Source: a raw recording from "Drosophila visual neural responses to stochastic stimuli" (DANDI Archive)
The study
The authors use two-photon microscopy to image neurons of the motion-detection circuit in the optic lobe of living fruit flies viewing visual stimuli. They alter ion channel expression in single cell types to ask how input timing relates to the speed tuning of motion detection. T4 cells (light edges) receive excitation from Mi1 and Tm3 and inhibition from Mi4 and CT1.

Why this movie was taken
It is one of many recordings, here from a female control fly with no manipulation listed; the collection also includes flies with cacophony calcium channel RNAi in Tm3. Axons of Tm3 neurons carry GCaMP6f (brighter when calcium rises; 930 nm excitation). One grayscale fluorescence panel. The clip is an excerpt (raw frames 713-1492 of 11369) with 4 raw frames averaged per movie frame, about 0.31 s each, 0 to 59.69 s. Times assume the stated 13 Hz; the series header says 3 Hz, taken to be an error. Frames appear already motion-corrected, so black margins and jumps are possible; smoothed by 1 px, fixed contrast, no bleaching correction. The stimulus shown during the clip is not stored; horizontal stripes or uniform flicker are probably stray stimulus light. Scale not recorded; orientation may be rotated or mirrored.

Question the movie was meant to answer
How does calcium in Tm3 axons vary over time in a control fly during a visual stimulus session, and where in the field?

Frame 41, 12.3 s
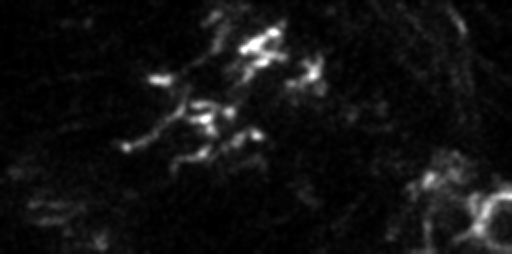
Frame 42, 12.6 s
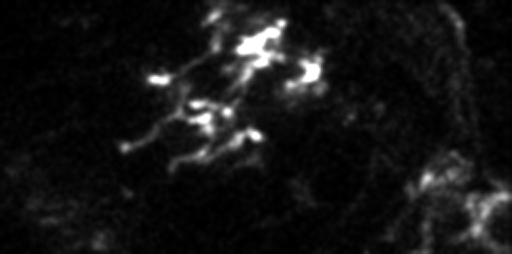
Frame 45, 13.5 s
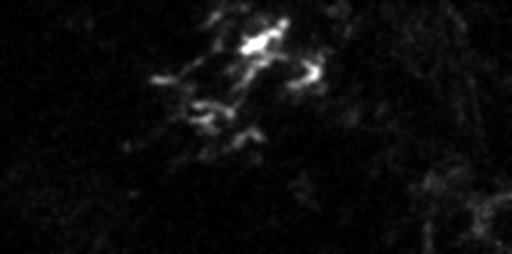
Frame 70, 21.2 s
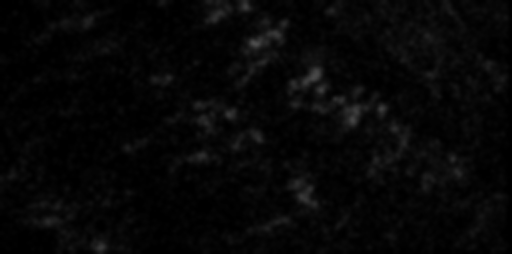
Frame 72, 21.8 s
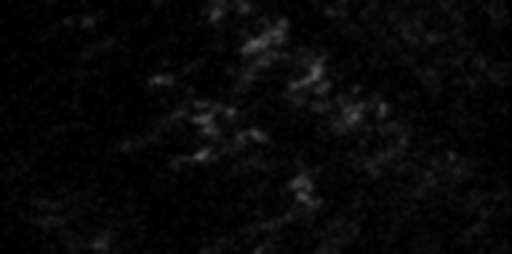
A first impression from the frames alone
The linking strand becomes continuous as bursts age, changing from beads to shaft. Seen: at burst onset the segment below the upper-centre cluster is mostly separate beads (12.3, 22.2, 30.2 s). Later in the same bursts, while the boutons fade, it is a long, thin, continuous line (13.5, 23.4, 32.0 s). Similar thin strands appear late in other activity at 40.9 and 59.7 s. Inference: calcium may enter at boutons and then spread or persist in the shaft, or the shaft may clear it more slowly. A single focus drift would not repeat in step with bursts, although stimulus-locked or behaviour-locked brain motion could.

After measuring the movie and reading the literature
One thin axon strand lags its bright bead
In one fly, one thin strand of labelled Tm3 axon brightened roughly a sixth of a second after the bead at its top in all eight activity episodes, but it was already a line when bursts began, and strands in five other recordings showed no general delay, so the cause is untested.

What would decide this could not be run: a red marker against axial motion, a single labelled cell, and frames faster than 0.31 s. The cause is therefore untested, and the count is one strand in one fly.

Seen: the strand below the upper-centre cluster is late relative to the bead at its top. A low-pass of the bead by about half a frame, near 0.15 s, describes it, and the lag is positive in 8 of 8 episodes, four large bursts and four weaker ones. At equal bead level it is 1.4-2.1 times brighter on the fall than on the rise in 4 of 4 bursts, while the two beads agree to about 10%. All 18 shifted ROIs give the same value, and clipping a trace produces the opposite sign.

Not seen: beads turning into a line. Brightened, the strand is already a line in the first burst frames, and the dark gap to the lower bead remains. It does not clear more slowly. The first reader noticed a real change of relative brightness, exaggerated by clipped boutons. That change is not monotonic: the frame before onset often has a higher ratio than onset itself.

Measurements against any simple shaft rule: relative to the top cluster, knob and bouton R the strand is later in only 5, 4 and 6 of 8 episodes. Two other strands lead in some bursts. Across six movies strands as a class do not lag beads; local pairs lean late here, 19 against 9, and early in one control, 14 against 4.

Two explanations remain close. Cell- or column-specific timing (about 42%) fits patchy lag maps that change between bursts, but no other ROI tested matches the strand without delay as well as the delayed bead does. Calcium entering at the bead and followed by the shaft (about 33%) fits the 8 of 8 lag and a delay that grows along the strand, from 0 to 0.75 frame. Yet bead light mixing into near pixels predicts that gradient too, and it is disordered outside bursts. Indicator nonlinearity and axial motion are less likely, not excluded.

Averaging four frames should not create a lag but makes its size approximate; one plane allows cells at different depths to mix.

The source paper could not be opened, and its abstract does not mention the effect. The nearest paper opened, PMC10616905, shows that boutons of one fly axon differ in calcium plasticity. New here is only a small lag in one Tm3 strand, so interest is low.

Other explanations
1. Calcium enters at the bead and the shaft follows: about 33%. For: 8 of 8 episodes; tau grows along the strand from the bead, 0, 0.5, 0.5, 0.5, 0.75, 0.75, 0.75 frame, which corrects my earlier statement that there was no gradient. Against: bead light mixing into near pixels would give the same gradient; outside bursts the gradient is -0.25, -0.25, 0.75, 0.75, 0.5, 0.5, -0.5, not ordered; no class effect in 6 movies; two other strands are not consistently late.
2. GCaMP nonlinearity or saturation: about 12%. For: bright boutons stay near the clip level for several frames. Against: lag also in weaker episodes, 4 of 4.
3. Axial or behaviour-locked motion: about 8%, not testable with one plane and no red marker. Against: in-plane shifts within 2.5 px, bead-to-bead ratio constant, quiet-epoch patterns r 0.96-0.98.
4. Light from the top cluster: about 3%. Adding it raises R2 only from 0.908 to 0.920.
5. Display clipping: about 2% as sole cause. Clipping one and the same trace gives tau 0 or negative, the opposite sign.

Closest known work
Nearest opened: PMC10616905 (keyword passages): calcium in single boutons of fly Kenyon cell axons; sibling boutons of one axon differ in plasticity. Same: sub-axonal calcium differences in the fly. Differs: other cell, amplitude and plasticity, no shaft delay in the passages read. Left as new: a bead-to-strand lag near 0.15 s in one Tm3 strand, n = 1.
PMC5818553 (opened, keyword passages): GCaMP rise and decay differ between larval motor bouton types with calcium entry and clearance; no bouton-shaft comparison in the passages read.
PMC6664352 (opened, keyword passages): review; bouton transients of one neuron vary more than tenfold, and shaft and spine can differ in diffusion and decay; mammalian.
PMC8371135, PMC7655108, PMC7541083: not opened, leads only.

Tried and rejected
Slower clearance. Closing of the gap. General shaft lag: null by class, pairs inconsistent in sign. Clipping as sole cause: wrong sign. In-plane drift, lasting focus change. Top-cluster light.
Could data handling have made it? Four-frame averaging acts equally on both ROIs and is linear, so it should not create a lag, but tau is half of the 0.31 s sample and its value is approximate (inference). Line-scan delay over the 20 displayed rows is a few milliseconds at 13 Hz (inference). The file is one plane, so depth neighbours can mix. The excerpt is 780 of 11369 raw frames; repeat over the rest was not testable. ROIs were chosen by eye; the 8 episodes are not independent animals.

